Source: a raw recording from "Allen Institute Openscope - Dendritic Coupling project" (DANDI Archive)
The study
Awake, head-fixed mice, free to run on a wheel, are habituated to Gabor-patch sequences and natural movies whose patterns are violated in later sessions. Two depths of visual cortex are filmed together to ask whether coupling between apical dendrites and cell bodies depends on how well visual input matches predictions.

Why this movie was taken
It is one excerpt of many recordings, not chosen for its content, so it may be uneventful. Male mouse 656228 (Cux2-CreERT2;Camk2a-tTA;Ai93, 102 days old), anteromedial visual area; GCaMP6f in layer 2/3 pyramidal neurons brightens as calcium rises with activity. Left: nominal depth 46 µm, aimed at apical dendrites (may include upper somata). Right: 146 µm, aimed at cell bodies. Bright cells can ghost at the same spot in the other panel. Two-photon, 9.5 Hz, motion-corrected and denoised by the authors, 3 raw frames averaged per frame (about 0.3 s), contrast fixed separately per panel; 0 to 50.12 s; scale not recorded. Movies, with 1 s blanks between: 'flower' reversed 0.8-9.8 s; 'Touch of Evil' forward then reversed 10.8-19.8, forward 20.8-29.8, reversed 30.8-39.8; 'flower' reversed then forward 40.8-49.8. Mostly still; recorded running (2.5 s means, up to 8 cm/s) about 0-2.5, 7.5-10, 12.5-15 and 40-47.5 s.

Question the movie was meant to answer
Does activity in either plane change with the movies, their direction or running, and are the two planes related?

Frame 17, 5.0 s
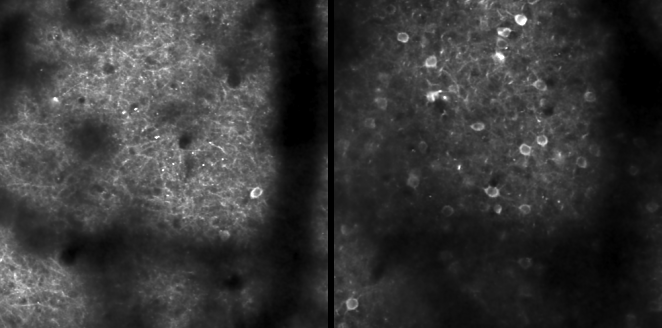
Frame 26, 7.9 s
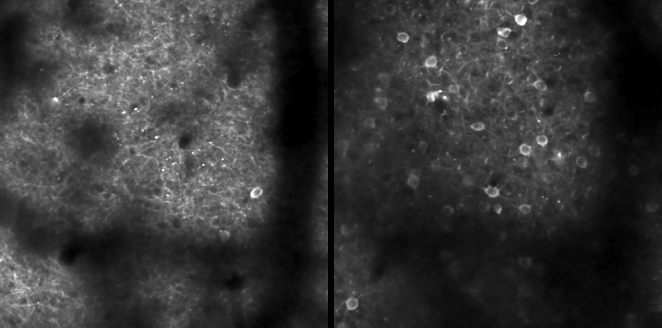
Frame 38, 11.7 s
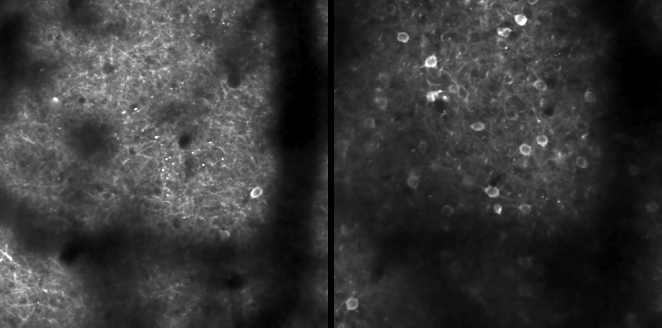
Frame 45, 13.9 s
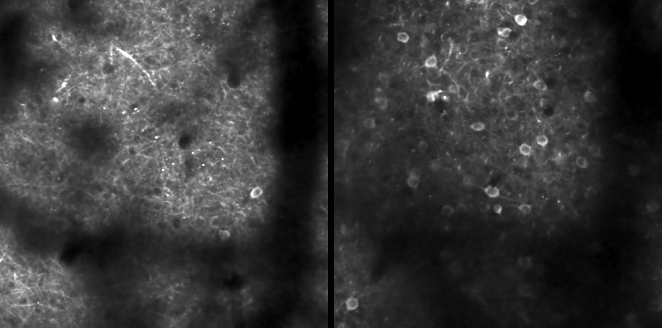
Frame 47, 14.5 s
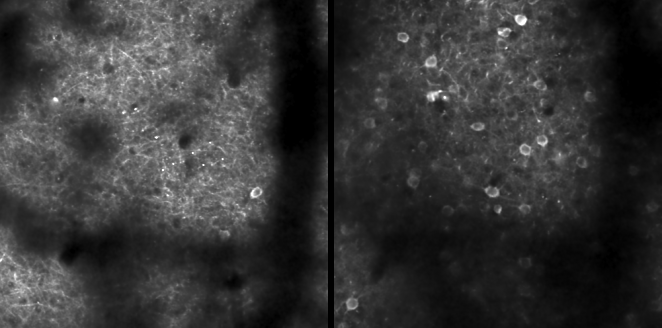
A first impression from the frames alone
A hidden deep neuron flares about 3 s after the start of all five clips, whatever the clip. Seen: the compact site flares at about 3.5, 13.9, 23.6, 34.0 and 43.8 s. From the background, clips start at 0.8, 10.8, 20.8, 30.8 and 40.8 s, so latencies are about 2.7, 3.1, 2.8, 3.2 and 3.0 s: five of five clips, spanning two films, both directions, and with or without running. The notes treated these bouts separately and reported no clip effect. Inference: the neuron may respond at a fixed delay after clip onset (a late onset response, adaptation or learned timing), or an intrinsic rhythm near 0.1 Hz (arousal, vasomotion) may have fallen in step with the 10 s schedule. One film feature cannot easily explain it, because content differs. Cautions: the site also flares at about 30.9 and 45.1 s and more weakly near 17.0 s, the alignment was found after the fact, and many elements were available to choose from.

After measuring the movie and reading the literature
Cell group fires once per clip, on schedule
In one mouse's higher visual area, a small set of linked cells or branches fired about three seconds into all five film clips shown, whatever the labelled film, direction or running, but on another day the same places fired about seven and a half seconds into only three of five clips, so there is no fixed three-second delay and the cause is still open.

First, what is missing or against: the stimulus frames, photodiode, full session and spontaneous periods were not available, so the cause is untested; and the 3 s delay does not recur in any of five other movies.

The reader's observation is right. A compact bright process in the deep plane flares in five of five clips, 2.7-3.0 s after labelled onset (SD 0.12 s), with extra events at other times including one in a blank. Shifting the clips against each other rarely reproduces this, even allowing for 251 candidate sites (family-wise p=0.004), though that null is liberal: other recordings give small p values at clip edges, and a few wrong periods do too. There is no displacement and little brightness change at the flares, and at least two fall while the mouse is still.

It is not one hidden neuron acting alone. Six of 251 sites pass the clip-locking threshold, and 22 correlate with one of two locked deep sites. Another deep site is tighter still, at 2.79-3.00 s in five of five. The superficial members traced are strong in only three of five. Whether these are several neurons or branches of few cannot be told.

The fixed-delay interpretation fails. When main-movie positions were transferred blind to timing into rec_15985006, they stayed co-active far beyond random sets (p=0.0002) and fired at 7.4-7.7 s in three of five clips with three labels (timing p=0.027). In rec_15984934 co-activity is weaker (p=0.0006) and clear peaks fall in two clips only, 6.7-6.8 s, both labelled 'worms': an ordinary film response would do. In a different mouse, two of 97 sites fire 5.0 s into five of five clips across three labelled films. The fast runner shows nothing comparable, nor does the Gabor movie.

So locking to the clip cycle across labels is supported in three of five natural-movie recordings, in two mice. Small jitter makes a free 0.1 Hz rhythm unlikely. I cannot separate labels or a clip clock that do not describe the screen, film features shared by chance, and a real clip-time signal. Clip similarity follows labels only partly.

Nearest opened work is an elapsed-time code in medial visual and parietal cortex, with gaps up to 2.5 s; precise movie episodes, AM-PM movie fields and drifting movie responses are also known. I found no report of locking at the same clip time across different films. The next step is to align the full session to the real stimulus frames.

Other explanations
Intrinsic ~0.1 Hz arousal or vasomotor rhythm (about 10%): for, the blank-period event at 30.7 s and 10 s spacing; against, 0.1 s jitter over five cycles, small whole-field change, clips with no event in rec_15985006, 10.0 s spacing in another mouse, nothing significant in the Gabor movie. The Gabor movie is a different mouse from the main one, so this is a weak control.
Chance and selection among sites (about 10%): family-wise p=0.004, but the null is liberal and the alignment was found after the fact; an independent mouse gives p=0.001.
Running (under 3%): the 23.6 and 33.7 s flares occur at 0 cm/s.
Label or clock error (inside a): would make content independence trivial. A session-specific time offset would turn an onset, offset or blank response into 2.8 or 7.5 s.
Mirrored feature (speculative): 2.8 s reversed and 6.75 s forward sum to 9 s plus two 0.28 s latencies, but this needs wrong labels for the two clips here that begin forward, and 7.5 s fits badly.
Crosstalk or motion (under 2%): sites differ in shape and position between planes; no displacement.
Could processing make it? Averaging 3 frames and the authors' denoising blur time by tenths of a second; they cannot create 10 s spacing. Excerpting can mislead: each excerpt holds five clips of a long session and was cut to start about 0.8 s before a clip, so the locking may not hold elsewhere.

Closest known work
Nearest: PMC13496207 (opened in passages): L2/3 of medial visual area PM and PPC carries a population code for elapsed time after a stimulus, intrinsic and not predictive. Same: passive mice, time since stimulus, medial higher visual cortex. Differs: ramps over 0.5-2.5 s gaps after identical stimuli. Left as new: brief bursts seconds into clips with different film labels, at another time on another day.
PMC8397750 (opened in passages): V1 neurons fire in sparse episodes precise in film time, gain unstable over weeks. Differs: one repeated film, times stable.
PMC8397766 (opened in passages): gain and loss of response peaks to a natural movie across sessions; could fit the changed delay.
PMC10619982 (opened in passages): 97% of LGN, V1 and AM-PM neurons have movie fields, using Touch of Evil. Differs: no test across films.
PMC10849505 (opened in passages): temporally specific activity in V1 L2/3 in learned sequences and omissions. Differs: subsecond, stimulus-bound.
PMC11023696 (abstract only): vasomotion entrained by 0.25 Hz visual stimulation; bears on the rhythm rival.

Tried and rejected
Fixed 3 s delay as a stable property: not seen in either other session of this mouse. First cross-session sets were picked partly from co-timed sites, which is circular; they gave 3 of 5 clips in rec_15984934, while the unbiased transfer gives 2 of 5 clear peaks, so the earlier statement was narrowed. Motion and whole-field brightness: rejected. Diagonal-branch trace in a check was contaminated by neighbouring bright structures and is not used; the horizontal process does follow the site (r 0.73-0.79). Label-based population similarity: no convincing match in the main movie, partly right elsewhere. Matching clips by label between days found no convincing match. The soma at (499,57) is unrelated (r=-0.09).

